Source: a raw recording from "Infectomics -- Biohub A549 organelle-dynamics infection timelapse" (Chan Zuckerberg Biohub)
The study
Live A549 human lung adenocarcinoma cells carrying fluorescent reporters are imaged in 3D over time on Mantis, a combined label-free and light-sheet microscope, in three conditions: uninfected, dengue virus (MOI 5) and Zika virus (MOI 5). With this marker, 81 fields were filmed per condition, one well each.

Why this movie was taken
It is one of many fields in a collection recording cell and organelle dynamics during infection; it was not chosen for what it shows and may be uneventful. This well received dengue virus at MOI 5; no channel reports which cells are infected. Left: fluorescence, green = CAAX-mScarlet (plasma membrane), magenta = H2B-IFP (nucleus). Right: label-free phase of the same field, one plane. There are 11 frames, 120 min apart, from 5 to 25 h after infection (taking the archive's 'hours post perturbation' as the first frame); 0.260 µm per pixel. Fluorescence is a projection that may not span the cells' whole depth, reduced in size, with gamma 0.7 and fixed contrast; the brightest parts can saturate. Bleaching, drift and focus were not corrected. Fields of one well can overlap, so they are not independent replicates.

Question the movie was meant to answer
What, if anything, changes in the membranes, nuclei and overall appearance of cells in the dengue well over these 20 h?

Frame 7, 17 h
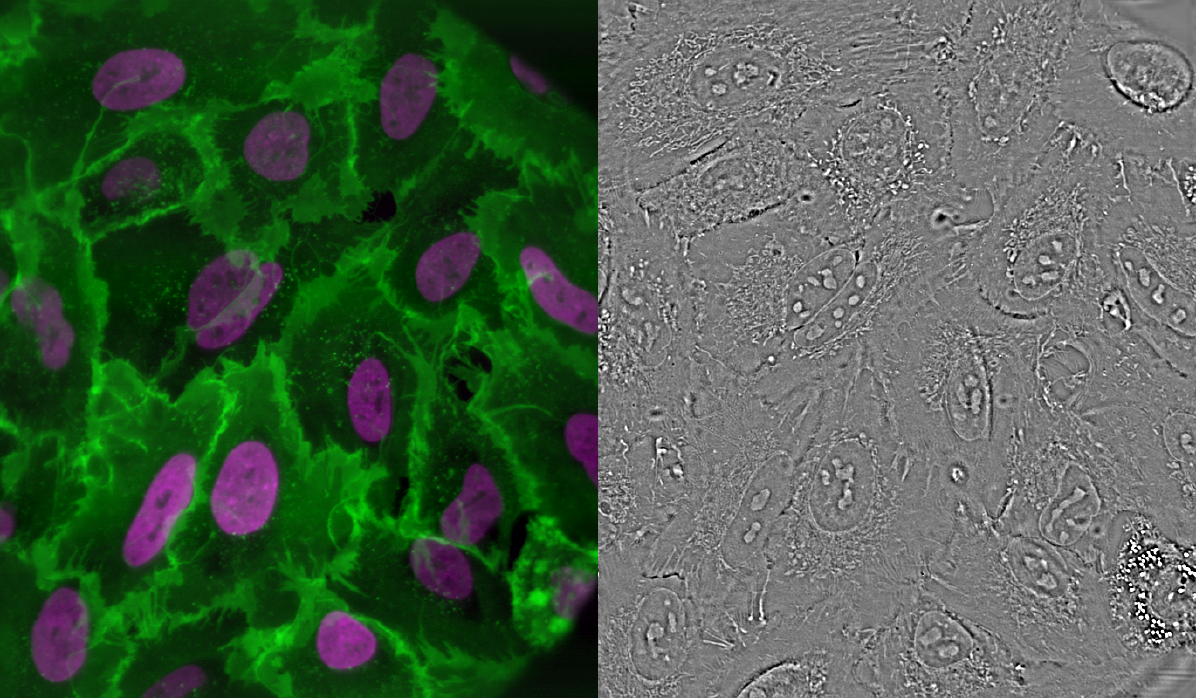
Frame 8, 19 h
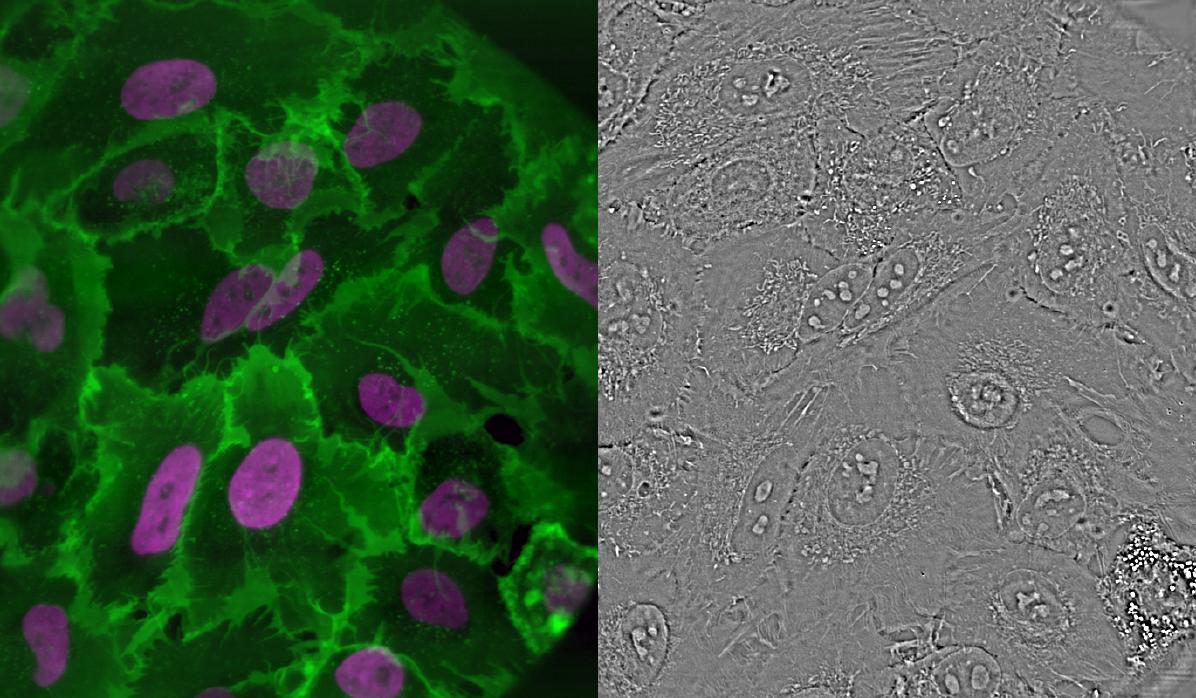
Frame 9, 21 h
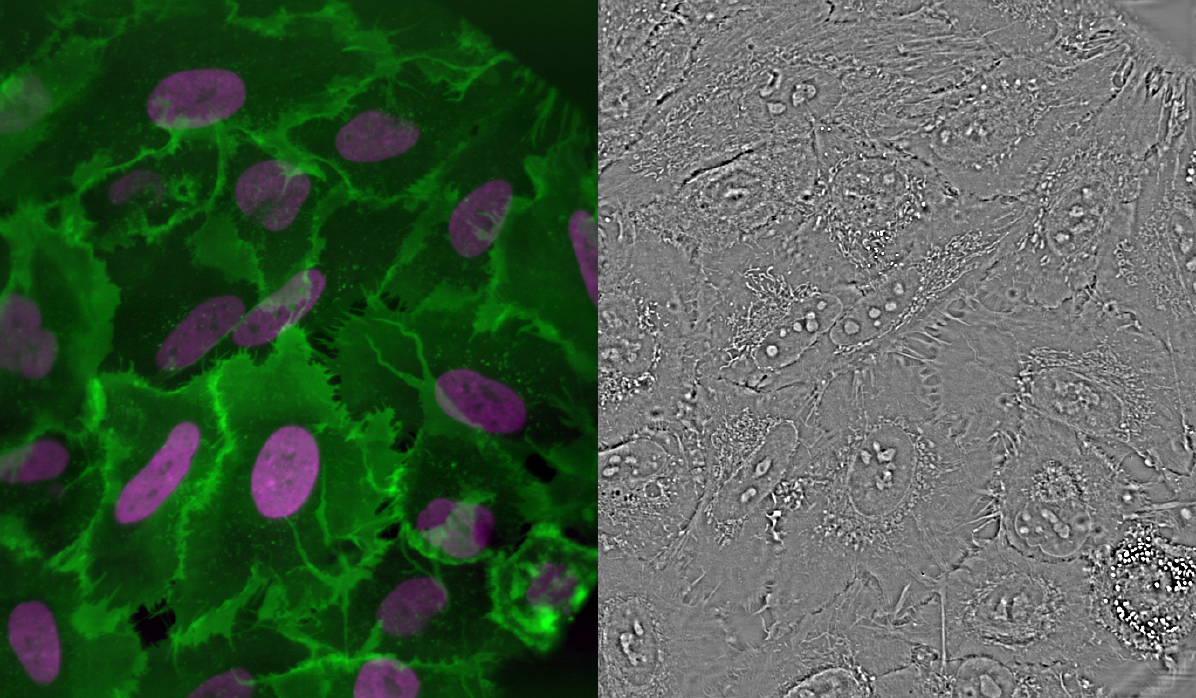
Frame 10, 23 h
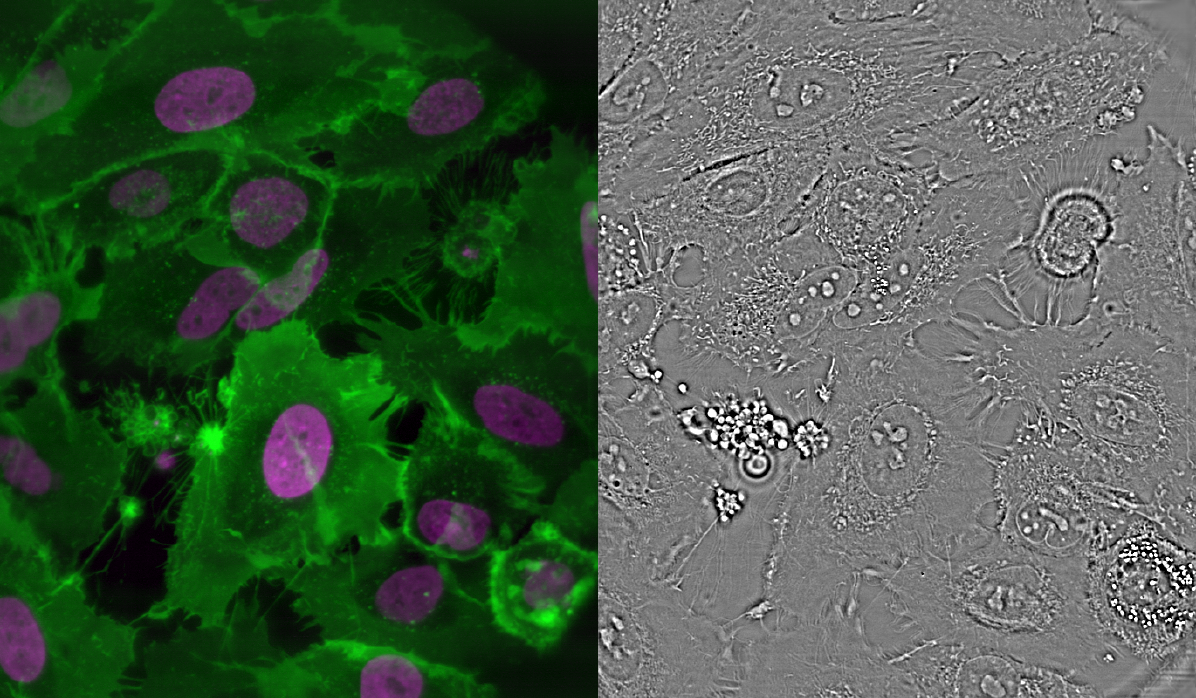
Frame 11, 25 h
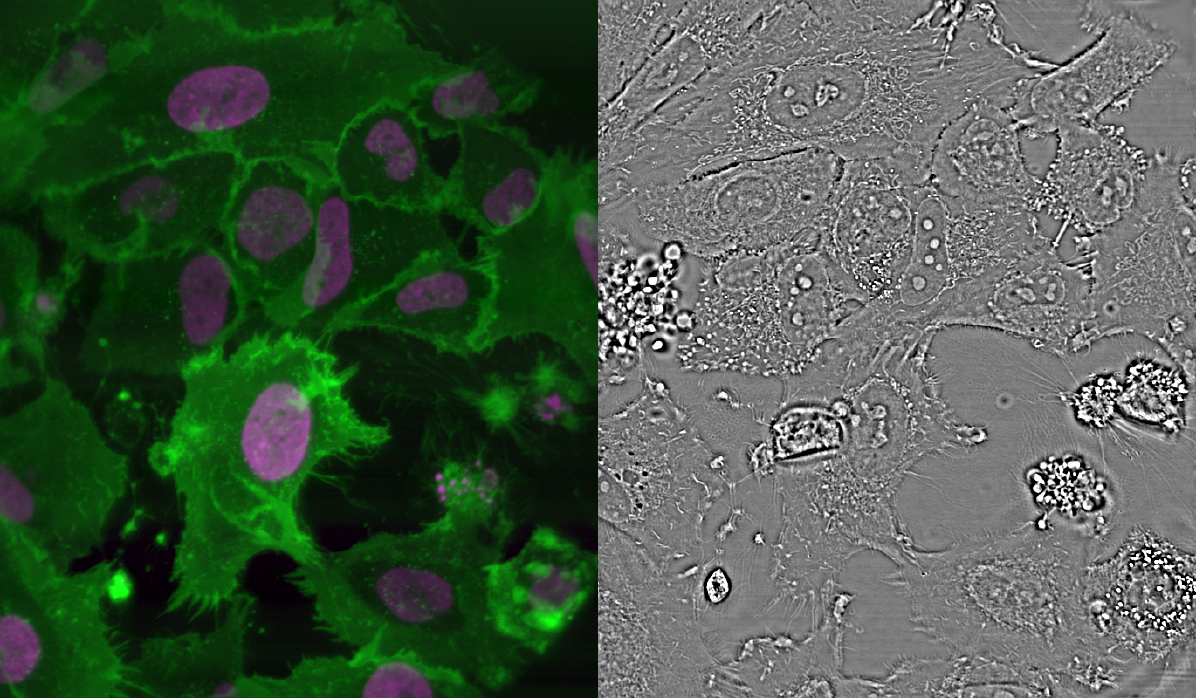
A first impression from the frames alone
Deaths bunch into the last four hours after about 16 h with no clear new death. Frames: no flat cell is clearly lost from 5 to 21 h. One lower-left cell is blebs with small H2B bodies at 23 h. By 25 h at least two cells right of centre, and most likely one at the left edge, have probably died too. One corpse right of centre holds a cluster of small H2B spheres, as in apoptotic nuclear fragmentation. Earlier comparison found late corpses in two other dengue fields and none by 25 h in three uninfected fields. Other work reports dengue death of A549 cells as prominent only at 48 h, so these would be early. Inference: a common infection clock, signals or lost support from the first corpse, or stress in this well could bring deaths close in time. Four deaths in one field cannot separate these.

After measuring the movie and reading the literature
Four lung cells die late in dengue field
In one dengue-exposed field of lung cells, 4 of about 19 cells broke down into blebbing remains between 21 and 25 hours after 16 hours with no death that we could see, but whether dengue caused this, or whether the deaths are linked to each other, was not tested.

First, what could not be tested. Whether dengue caused these deaths needs antigen staining, mock inoculum and replicate wells; whether they are apoptosis needs a caspase readout; whether they are linked needs many fields and finer sampling. None was available. In the comparison I could make, the four-death cluster itself did not repeat: 0 of 2 other dengue fields.

What is seen is firm. In the main field 4 of about 19 cells present at 21 h become blebbing remains by 25 h. A is smooth and elongated at 21 h and blebs with small H2B bodies at 23 h. Neighbours B and C are flat at 23 h and dead at 25 h, C's nucleus having become many small spheres, as in apoptotic fragmentation. D, at the edge and least secure, goes from large lobed nuclei to a small condensed body under a bubbled mass. I saw no clear in-field death from 5 to 21 h. High-contrast phase area, 1.2-1.5% through 21 h, rises to 4.0% and 8.4%. Automatic nucleus counts do not show the loss (19, 16, 20), because cells move in.

The projection cannot have made these deaths, since a separate phase channel agrees and bleaching is gradual. But a projection of limited depth and a single phase plane can miss floating corpses, in earlier frames and in controls, and 2 h sampling can merge separate deaths. The field was also picked for its deaths.

Elsewhere, 2 of 2 other dengue fields have some late corpses, with about one probable in-place death each and some that may have floated in. No new late death was seen in 2 of 2 uninfected fields, though one holds debris and an unresolved rounded object; odd chromatin at 25 h in the other is mitosis. The one Zika field has a bubbled mass at 9 h and corpses from 13 h.

Four of four deaths in the last fifth of the film argues against a constant rate (p=0.0016; up to 0.014 for any adjacent pair), but post hoc. A hazard rising toward a day gives the same picture. B-C and A-D are near pairs (33 and 49 um), but B and C lie 78-95 um from the first corpse, and the bright cell beside A survives.

Nearest opened paper: PMC3817122, 16.2% death of A549 at MOI 5 with 48 h in the legend. Only an apparent onset time is left as new. Best reading: ordinary virus-associated apoptosis becoming visible near 24 h, with stress in this well a serious rival.

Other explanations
1. Well- or inoculum-specific stress - about 25%. For: one well per condition, controls got no virus or vehicle; films cannot separate this from infection. Against: none decisive; the Zika well also received an inoculum. 2. Local propagation, lost support or shared signals as the main cause - about 10%. For: B-C (33 um) and A-D (49 um) are near pairs. Against: B and C are 78-95 um from the first corpse, and the bright spread cell beside A survives; four events at 2 h sampling cannot test it. 3. Light damage or crowding - about 7%. For: exposure accumulates; no no-light control. Against: no new late death seen in 2 of 2 uninfected fields on the same schedule; the brightest cell beside A survives. 4. Mitosis or drifting corpses mistaken for death - about 3% for the main four, whose nuclei were followed; a real problem for some comparison corpses.

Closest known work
Nearest: PMC3817122 (opened, passages): A549, dengue, MOI 5; 16.2% cell death by sub-G1, Figure 4 legend giving 48 h of infection; also TUNEL and caspase assays. Same cell line and MOI; differs as a population endpoint. What is left: an apparent onset at 21-25 h for four cells in one field, with infection unconfirmed; a timing detail, not a new phenomenon. PMC4697809 (opened, passages): live-cell dengue spread; death 'not prominent' at low MOI; infected cells said to undergo apoptosis. PMC7349056 (opened, passages): Zika in A549; shrinkage and blebbing at 4 days, MOI 0.1; death in RIG-I knockouts, while wild-type confluency was unaffected at 6 days, which speaks against early Zika killing of wild-type cells at that low dose. PMC8024479 (opened, passages): flavivirus apoptosis review. PMC9640912 (opened, passages): live dengue ER reporter; no death timing found. PMC3360353, PMC5690425 (search result only).

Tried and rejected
Automatic nucleus counts as a death measure: rejected; cells enter and leave and bleaching changes segmentation (main 19, 16, 20 in the last three frames, so the count does not itself show a loss of four). High-contrast phase area as a corpse count: it also picks up vacuolated cells, mitoses and vesicles; the main late patches were inspected by eye, but not every detection. Late H2B figures in uninfected 000003 as control deaths: rejected as mitoses. Spread between neighbours: too few events. Tests needed and not run: all 81 fields per condition, replicate wells, mock inoculum, antigen and caspase readouts, no-light control, finer sampling (none in the tools); blind scoring was not done. Of the eight other movies, five is the limit, so two dengue and one uninfected... films offered in the list (dengue 003008 and 002006, uninfected B2 006008) were not opened.

